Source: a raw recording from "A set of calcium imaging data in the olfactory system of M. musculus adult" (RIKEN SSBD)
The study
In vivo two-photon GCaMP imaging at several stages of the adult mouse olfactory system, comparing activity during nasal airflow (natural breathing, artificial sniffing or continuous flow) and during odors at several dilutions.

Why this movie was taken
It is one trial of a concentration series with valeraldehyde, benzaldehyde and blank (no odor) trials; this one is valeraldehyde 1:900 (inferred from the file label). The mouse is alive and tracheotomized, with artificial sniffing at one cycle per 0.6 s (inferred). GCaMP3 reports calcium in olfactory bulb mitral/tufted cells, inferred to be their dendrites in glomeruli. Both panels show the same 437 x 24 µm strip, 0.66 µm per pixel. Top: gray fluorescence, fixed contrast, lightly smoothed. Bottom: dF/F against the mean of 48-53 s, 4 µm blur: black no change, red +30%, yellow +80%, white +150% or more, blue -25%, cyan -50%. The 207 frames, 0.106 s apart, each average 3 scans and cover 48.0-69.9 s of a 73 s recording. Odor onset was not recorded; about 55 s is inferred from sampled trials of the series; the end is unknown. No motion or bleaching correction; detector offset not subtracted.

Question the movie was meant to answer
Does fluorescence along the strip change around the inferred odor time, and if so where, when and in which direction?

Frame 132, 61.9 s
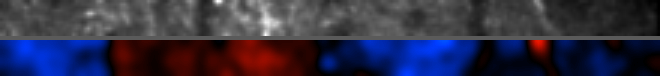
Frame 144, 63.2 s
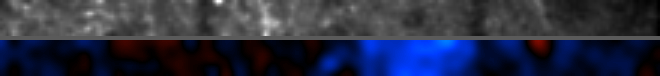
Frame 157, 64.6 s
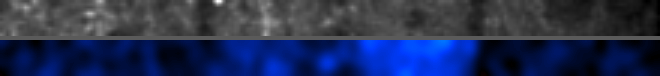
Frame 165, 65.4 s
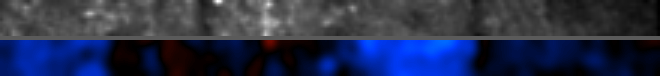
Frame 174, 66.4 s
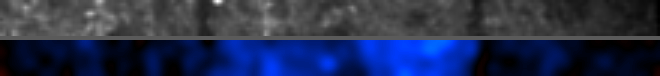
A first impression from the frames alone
The most excited glomerulus goes silent and stops following sniffs for about 6 s after the odor, then regains them weakly. GCaMP3 in these tufts falls from a strong response to about 21% below the pre-odor mean. It stays there without sniff swings while the partner and the unit beyond the nearer gap resume theirs. Rises of 2-4% return from 67.8 s in the pre-odor phase. The low area has the same borders as the earlier response, and by the notes it is shallower at 1:2700 and absent in the blank. Inference: the receptor neurons adapted to valeraldehyde also stop answering airflow, so odor and airflow drive probably share the same axons. Lasting presynaptic inhibition or a slow afterhyperpolarization could do the same. An alternative not covered in the notes is local blood-volume increase after strong activity, which could absorb light over this glomerulus. It would dim the signal but should not by itself abolish the swings.

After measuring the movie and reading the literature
A strongly excited bulb unit briefly ignores sniffs
After about six seconds of a strong smell, the patch of one mouse's olfactory bulb that had responded most became dim and ignored eight sniffs in a row while two neighbouring patches followed the same sniffs, and then it gradually recovered.

Cause comes first because it is untested: only mitral/tufted calcium was imaged, without sensory-axon, airflow or valve records.

What is seen is firm. Before odor, glomerulus D brightened with each artificial sniff, by 11.3%. Valeraldehyde 1:900 drove it to a 124% peak. After the odor ended, near 61.2 s, it dimmed and its swing fell to 0.2%, inside off-frequency noise. Eight of eight consecutive cycles had peak-to-trough 2.0% or less, against at least 9.9% in ten of ten pre-odor cycles. Recovery began near 67 s and reached 9.2% peak-to-trough by 69 s. Neighbours B and C followed the same sniffs at 9-10%. The dimming is 21% on the display's scale and 33% after undoing gamma. Motion, duplicate frames and spatial averaging do not explain it.

Complete silence with recovery occurs in one of four odor trials. D's swing was reduced in four of four, slightly at benzaldehyde 1:8100 (8.8 to 7.2%), and not in the one blank. Across strongly excited regions with a measurable prior swing, six of seven weakened. Glomerulus A, the best benzaldehyde responder, went nearly flat after 1:8100 (4.3 to 0.8%); after 1:2700 it cannot be counted, having no measurable swing beforehand.

In D, mean and swing return together (r=0.94, 35 non-overlapping windows), and pixels with larger earlier swings dim more (r=-0.78, independent baselines). This suggests that part of D's resting calcium is sniff-driven. Absorption by blood would keep about two thirds of the swing.

Several results limit this. Region E lost swing in two trials without clear excitation. The pixel relation fails in A (+0.10, -0.44) and the amplitude-mean line fails in C (r=0.35). The dose order is rough. Glomerulus A kept its weak swing after valeraldehyde 1:900.

Sensory-neuron adaptation is favoured at about 50%, because habituation spares nerve-evoked responses (PMC4585128) and mitral/tufted suppression usually mirrors reduced glutamate (PMC8059884). Bulb inhibition remains possible: C looks similar while inhibited, and B and C rise after benzaldehyde. The blank shows changes in A and D, so the swings may partly be trace odor and their loss ordinary chemical adaptation. Shared odor and airflow axons are compatible with published work but not tested.

Seconds-long suppression of odor-excited glomeruli is published (PMC13066794). What remains is the loss and return of sniff locking, in one mouse with single trials. Iwata 2017, the likely source, could not be read and may plot these traces. The deciding experiment images sensory axons or glutamate with recorded airflow and a clean-air valve control.

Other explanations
1. Bulb-side suppression of the same glomerulus (presynaptic GABA-B or dopamine, local inhibition, mitral afterhyperpolarization, feedback). For: B and C show a dim, flattened state during odor (C swing 3.9% at -24%), and after benzaldehyde they rise to +24 to +54%, so the circuit changes after odor. Against: B and C resume within about a cycle while D takes seconds, which argues only against that same fast inhibition. About 35%.

2. Swings are partly ambient or contaminating odor rather than mechanical. For: in the blank A rises 22-23% during the odor window and D rises 11-12% with larger swings afterwards. Then the loss is ordinary chemical adaptation. Can coexist with the main reading or with 1; about 30% as a substantial contributor.

3. Blood-volume absorption. Predicts swing kept at about two thirds; it fell about 98%. Under 3% as sole cause; some contribution to the mean is not excluded.

4. Indicator nonlinearity. GCaMP3 at low calcium could hide small transients, so 'ignores sniffs' means below detection.

5. Motion, focus, bleaching or global airflow failure: about 2%; B and C keep swinging and D recovers. E's weakening could reflect its dim signal or slow drift and is unexplained.

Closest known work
NEAREST: PMC13066794 (opened): mouse mitral/tufted dendrites in glomeruli, GCaMP6f; glomeruli active during odor are suppressed after it for seconds, and others become active. Same: the dim post-odor state and the post-odor rise in B and C. Left as new: loss and gradual return of the sniff-locked swing in proportion to the mean, not seen in the passages I read.
PMC4585128 (opened): habituation of odor responses spares nerve-evoked responses, so peripheral. Differs: sniff-driven activity not tested.
PMC8059884 (opened): M/T calcium suppression usually mirrors glutamate suppression. Differs: around odor presentation.
PMC7198493 (opened): mechanical puffs silence OMP-deficient sensory neurons. Differs: mutant cells, puff-driven.
PMC13116878 (opened): basal glomerular activity depends on sensory-neuron firing and airflow. Differs: no post-odor silence in the passages read.
PMC5719977 (opened): mitral adaptation to background odor.
PMC12506969, PMC7378796 (opened): airflow sensing, respiration locking; no post-odor loss in the passages read.
Connelly 2015 (PMC4299258) and Wu 2017 (PMC6596515): not readable.

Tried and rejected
Blood volume as sole cause: swing loss is not multiplicative. Global airflow stop, motion, duplicate frames: rejected. Chance weak swing: rejected by off-frequency and cycle-by-cycle tests. Bz 1:2700 glomerulus A as a repeat of sniff loss: withdrawn, no measurable prior swing. Pixel relation as a general rule: withdrawn, fails in A; an earlier version shared one baseline, and with independent baselines D still gives -0.78. Amplitude-mean line as a general rule or as a test of sensory against bulb origin: rejected, absent in C overall (r=0.35), though C with inhibition in Val and blank trials gave a similar line (r=0.94). Dark gaps as vessel controls: uninformative, contaminated by neighbours. 'Absent in the blank': suppression is absent, but the blank has its own positive changes.

